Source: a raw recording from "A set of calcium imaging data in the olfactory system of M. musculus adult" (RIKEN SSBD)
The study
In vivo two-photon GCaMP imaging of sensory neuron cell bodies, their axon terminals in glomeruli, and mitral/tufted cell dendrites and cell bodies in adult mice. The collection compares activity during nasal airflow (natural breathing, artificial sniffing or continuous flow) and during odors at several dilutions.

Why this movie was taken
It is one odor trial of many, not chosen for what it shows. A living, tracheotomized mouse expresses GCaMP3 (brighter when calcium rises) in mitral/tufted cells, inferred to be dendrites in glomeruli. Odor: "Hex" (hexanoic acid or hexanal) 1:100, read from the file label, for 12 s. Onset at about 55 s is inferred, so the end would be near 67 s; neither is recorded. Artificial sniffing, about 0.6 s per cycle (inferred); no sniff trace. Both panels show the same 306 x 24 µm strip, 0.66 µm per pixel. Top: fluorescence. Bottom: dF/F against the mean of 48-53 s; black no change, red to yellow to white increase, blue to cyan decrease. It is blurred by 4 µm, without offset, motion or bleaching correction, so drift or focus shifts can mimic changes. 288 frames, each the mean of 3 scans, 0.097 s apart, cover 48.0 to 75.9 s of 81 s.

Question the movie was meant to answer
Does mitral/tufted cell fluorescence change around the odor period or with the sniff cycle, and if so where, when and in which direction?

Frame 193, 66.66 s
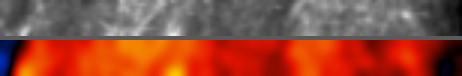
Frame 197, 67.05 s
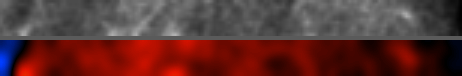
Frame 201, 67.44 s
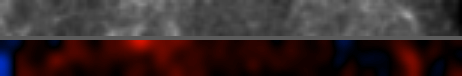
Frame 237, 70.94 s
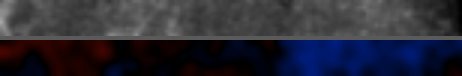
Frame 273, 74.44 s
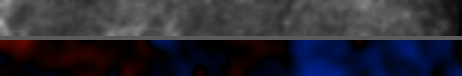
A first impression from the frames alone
A focal calcium elevation outlasts the odor by several seconds. Frames: at 67.44 and 67.83 s this patch is among the strongest positive points in the second territory. It stays positive at 68.71 and 69.48 s while its surround is near zero or slightly negative, and weaker positive signal is seen there at 71.82 and 73.47 s. It was also relatively high in late odor troughs such as 64.62 s. The notes describe only a general residual. Inference: one cell or dendritic segment may keep firing, hold calcium longer through buffering or stores, or recover slowly, while its glomerulus returns to baseline. Slow residual displacement of a bright structure at the edge could mimic it.

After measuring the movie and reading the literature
One bulb cell stays active after odor stops
When the odor stops, the tissue around it in this strip of mouse olfactory bulb goes quiet within about a second, but one cell-shaped spot stays bright for another three to four seconds, in all four repeats of the test in the same place.

What cannot be settled comes first. There is no odor-free trial, wider field, spike recording or airflow trace, so cause and cell type are untested. Clear renewed rises appear in only 2 of 4 trials, and not in the main movie.

Fluorescence in this strip of mouse olfactory bulb rises with the odor and pulses with every artificial sniff. When the odor ends, the tissue below the patch falls to near baseline 0.5-0.8 s after the last pulse; the patch takes 3.0-4.2 s, in 4 of 4 trials. In the main movie it is 43% above baseline at 67.4-68.5 s, 22% at 68.5-70 s and 15% at 70-72.5 s, and has ended after 72.5 s, slightly earlier than the first reader thought. In every trial it is the strongest point of the post-odor map.

This is not motion or display. Shifting the baseline image by up to four pixels changes the patch by at most 5%. Without odor the patch never departs from its surround by more than 17%, against 43-64% after odor. Structure elsewhere stays largely unchanged, though a small focus change cannot be simulated from one plane. Averaging three scans limits timing, not the persistence.

The four-trial mean shows a spindle about 15 µm long, continuous with a faint process more than 50 µm long. That looks like one neuron or thick dendrite cut by the strip edge. The process is clear in trials 16 and 17, weaker in 19, and not separable from its neighbour line in the main trial.

Why it stays bright is partly answered. In trials 16 and 17 it rises again more than any of 54 control tiles, then falls by two thirds or more within half a second, so its calcium can clear fast. That favours irregular continued bursting. In trials 19 and 20 control tiles rebound as much, and a simple decay would do. Monotone decay is rejected in 1 of 4, and no single raw rebound is significant alone. Activity after odor is not clearly locked to sniffs, which argues against residual odor without excluding it.

The kind of result is known. The nearest paper opened shows sister tufted cells with different response durations and mitral responses outlasting sensory input, within single inhalations. Others show slow decays after long odors and post-odor activity in whole glomeruli. The source paper was not found, so whether it plots this is unknown. What is left as new is narrow: one spot, one field, one odor, repeated four times, against a silenced surround.

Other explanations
1. Slow clearance or buffering in one cell, no renewed firing. For: decay roughly fits exponentials of 1.5-2.4 s; trials 19 and 20 need no rebound. Against: fast falls after odor and tile-exceeding rebounds in trials 16 and 17. About 0.3.

2. The cell belongs to a neighbouring glomerulus outside the strip still driven by residual odor. For: patch at the edge, wider field not recorded. Against: after odor the 1.667 Hz amplitude is 0.026-0.057 versus 0.18-0.21 during it and rebound phases scatter; in the mean image its process runs inside the territory. Residual drive too weak or slow to lock is not excluded. About 0.2, overlapping with renewed firing.

3. Drift, focus or edge artefact. Against: shift simulation; no comparable excursion without odor; structure away from the patch largely unchanged. For: post-odor pattern correlation is slightly lower than between baseline halves, and a real z-shift cannot be simulated from one plane. About 0.04.

4. Noise, colour map, averaging or excerpting. Against: measured in the gray panel, 4 of 4 maps. Below 0.01 for the persistence. For the rebounds, the 0.29 s separation of averaged scans allows no better than 0.097 s timing, and heartbeat motion could alias into slow ripples; this was not tested directly.

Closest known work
Nearest opened: PMC6597857 (passages). Same: sister tufted cells of one glomerulus differ in response duration, and some mitral responses outlast any sensory input, attributed possibly to intrinsic bursting or external tufted drive. Differs: measured per inhalation, not seconds after a 12 s odor.

PMC13066794 (passages). Same: post-odor activity in mouse M/T dendrites long after offset. Differs: whole glomeruli, OFF pattern anticorrelated with ON; here an ON cell stays ON. It cites Patterson et al. 2013 (odor afterimage), not found or opened.

PMC4219419 (passages). Same: slow decays in some mitral cells and glomerular interneurons to 15 s odors; tufted cells adapt fast. Differs: in the passages read, no cell set against its silent neuropil at sniff resolution.

PMC3578271 (passages). Juxtaglomerular OFF cells. Differs: triggered by offset; this patch also responds during odor.

PMC5890244 (abstract in a check, one unrelated passage): sister M/T cells have diverse timing.

Left as new: only the four-times repeated contrast of one spot with its silenced surround for 3-4 s.

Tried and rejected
- Displacement: registration and simulated shifts cannot make the signal.
- Spontaneous fluctuation or slow drift: no comparable excursion without odor.
- Sniff-locked afterglow: not found, while the same measure finds 0.18-0.21 during odor.
- Renewed rises in every trial: rejected; 2 of 4 only by control tiles. An earlier null-based count of 3 of 4 included trial 20, which the tile control does not support.
- Strictly monotone decay: rejected in trial 16 only.
- Patch-process co-flicker as proof of one cell: not supported; correlation 0.57, 0.40, 0.55, -0.08, and an unconnected right-hand region gives 0.34-0.46 in trials 16, 17, 19.
- Process visible in the main trial alone: not separable from a line just above it.
- Persistence to 73.5 s: not supported.

